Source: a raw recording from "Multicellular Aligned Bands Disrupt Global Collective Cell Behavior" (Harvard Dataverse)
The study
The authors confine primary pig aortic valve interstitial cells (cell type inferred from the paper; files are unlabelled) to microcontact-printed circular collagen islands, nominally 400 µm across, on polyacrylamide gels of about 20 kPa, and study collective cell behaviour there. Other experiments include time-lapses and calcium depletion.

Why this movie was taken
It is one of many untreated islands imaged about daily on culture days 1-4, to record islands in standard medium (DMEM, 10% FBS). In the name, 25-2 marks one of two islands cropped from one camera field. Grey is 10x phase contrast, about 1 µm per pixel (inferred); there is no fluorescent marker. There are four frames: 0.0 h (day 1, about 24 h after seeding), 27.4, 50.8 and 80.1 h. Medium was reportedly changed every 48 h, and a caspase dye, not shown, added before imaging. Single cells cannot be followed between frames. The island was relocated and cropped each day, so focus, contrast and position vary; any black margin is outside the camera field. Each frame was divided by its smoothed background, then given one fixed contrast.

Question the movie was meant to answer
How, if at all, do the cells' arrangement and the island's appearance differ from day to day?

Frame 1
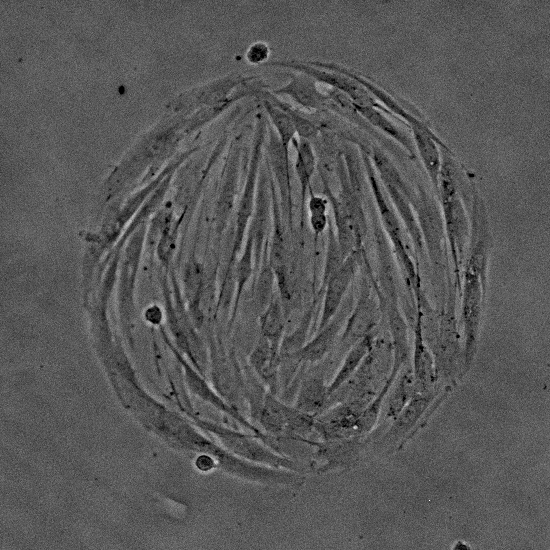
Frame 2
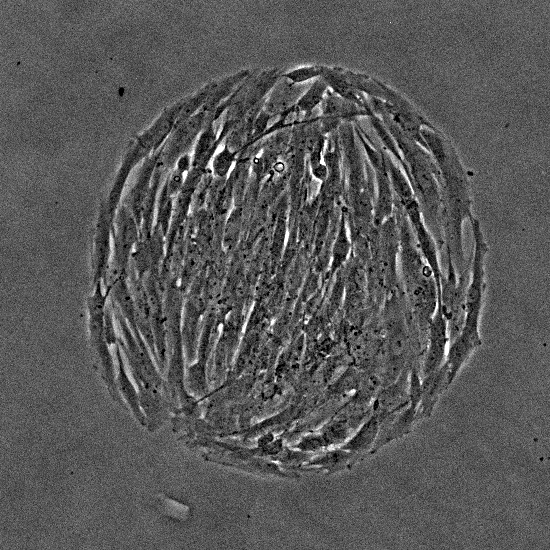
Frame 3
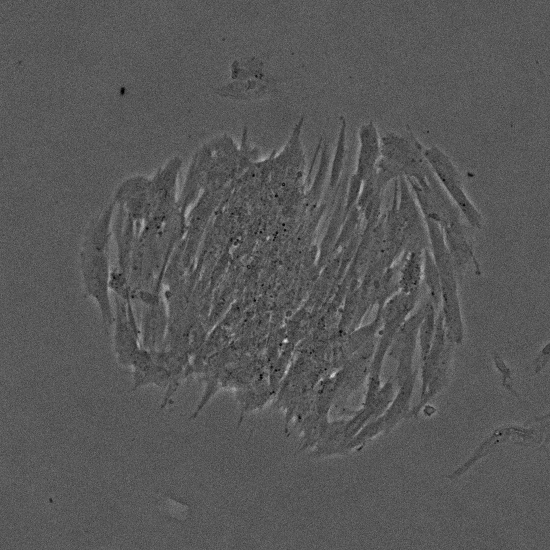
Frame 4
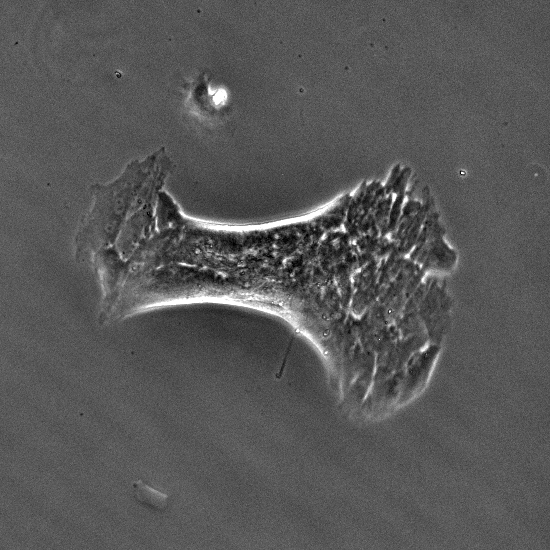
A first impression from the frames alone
The sheet lets go where aligned cells meet the rim end-on and holds where they run along it. Seen: on day 2 the layer is an intact disc. A day later both ends of the cell axis have receded into concave, spiked edges, while the flanks stay near their former limits. Earlier notes record axis-end openings in three other untreated islands. Established: elongated contractile cells pull mainly along their length, and in a disc that favours edge alignment an aligned layer tends to carry two half-integer defects near opposite edges. Inference: alignment, or the fan-like defect at each axis end, may set in advance where the rim fails. Daily sampling cannot separate higher traction from weaker rim adhesion, cell death or local print loss.

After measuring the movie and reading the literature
Cell sheet lets go at its alignment ends
In one of four islands a disc of aligned valve cells let go of its edge at both ends of the direction in which the cells point while the sides held; in the other three, openings were smaller, one-ended or partly elsewhere, though on average nearer the cells' axis than chance.

The cause cannot be tested here: there is no traction, adhesion, collagen or death image, and no blind reading of the full set of islands.

What is seen is clear in one of four islands. The valve cells lie nearly parallel from day 1, and on day 2 the layer is still a full disc pointing at about 77 degrees. By day 3 both ends of that direction have pulled back into scalloped, spiked edges: mean radius 210 to 154 px, against 205 to 194 px on the flanks. On day 4 the values are 67 and 183 px. Gel marks exclude a crop shift. Changing the threshold leaves 53-56 px of end recession, and degrading day 2 to day-3 contrast creates only 1 px. Background division or cropping therefore did not produce it.

The wording needs correcting. Outermost cells at the ends are oblique or run along the rim; the core converges into two fans, half-integer defects, just inside that cap. The top opening is also broad and lopsided.

The repeat is partial. Two-ended, same-day recession occurs in none of the three other movies. Each has at least one opening within 15 degrees of its day-2 axis, but pooled over four islands only 7 of 12 openings do; five are 24-62 degrees off. In 9-1 three of four openings are off-axis and the lower axis end holds; in 13-2 rim cells also peel from a flank. The mean deviation is 19.6 degrees against 45 by chance, and swapping axes between islands puts the true pairing first of 24. That argues against one stamping or handling direction, but angles were hand-read, unblinded, and probably from the islands that prompted the idea. An automatic gap test agreed in 25-2 and 13-2, was weak or contrary in 9-1 and contrary in 21-1, where it missed a visible hole.

The best inference, about 60%, is a contractile band that loads its ends until hold fails, then shortens. Weak attachment at the defect or between band and cap is the main rival; 21-1 opens behind a surviving cap. Axis and defect coincide, so they cannot be separated. Print loss is less likely: a spread remnant persists on vacated ground.

The source paper could not be read. Its title and 'Traction force with banding' show that this is its subject, and I recall, unverified, that it reports raised traction at band endpoints detaching aggregates. The nearest paper opened describes centripetal fibroblast retraction (PMC8478414). Beyond it, only the axis-directed form remains, and that is probably the authors' own result. Interest is modest.

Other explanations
1. Weak attachment at the fan defect or at the cap/band junction, without raised traction (about 20%). For: 21-1 opens behind a rim cap that stays. Against: in 25-2 the cap is lost too. May act together with the leading explanation.
2. Local loss or defect of printed collagen (about 7%). Against: discs intact on day 2; directions differ between islands and track each one's own axis; a spread remnant, probably a cell, sits on vacated ground at 0.94 R, 102 deg. Weak, as some cells also lie off the island. No collagen image.
3. Local cell death at the ends (about 7%). Not testable; caspase channel absent.
4. Medium change or dye handling (about 4%): could time the failure, not explain a different axis in each island.
5. Imaging artefact (about 2%): crop shift, threshold and contrast tested and excluded for 25-2. Axis-following in the other islands rests on hand reading and could carry reader bias.

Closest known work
Nearest opened: PMC8478414 (passages read): rat fibroblast discs retract to the centre on soft substrates, a contractility- and adhesion-dependent 'condensation tendency' likened to active dewetting. Same: contractile retraction from a disc. Differs: inward to the centre, not along one cell axis. Left over relative to it: the direction of retraction along a pre-existing axis, clearly in 1 of 4 islands.
PMC10334361 (source; could not be opened, only its record): same islands, bands and their traction; end-detachment recalled, not verified. It probably leaves little new.
PMC13469578 (passages read): model, motivated by MDCK layers, in which +1/2 defects concentrate stress and start holes. Differs: epithelial, extensile, simulated.
PMC10019763 (passages read): contractile myoblast nematic; stationary +1/2 defects start bilayers. Differs: no rim failure in the passages read.
PMC8767198 (abstract only): calculates defect positions in confined spindle cells.

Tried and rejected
Drift or crop error, threshold choice and low day-3 contrast, segmentation noise: none explains the recession. 'Cells meet the rim end-on': rejected at the outer rim. 'First openings of all islands within 14 deg', in my earlier draft: withdrawn; 5 of 8. Automatic gap mapping: unreliable, partly against. Defect list: noisy. 25-1: not available. Not runnable here: traction, myosin inhibition, imposed axis, labelled collagen, death channel, blind reading of all islands.

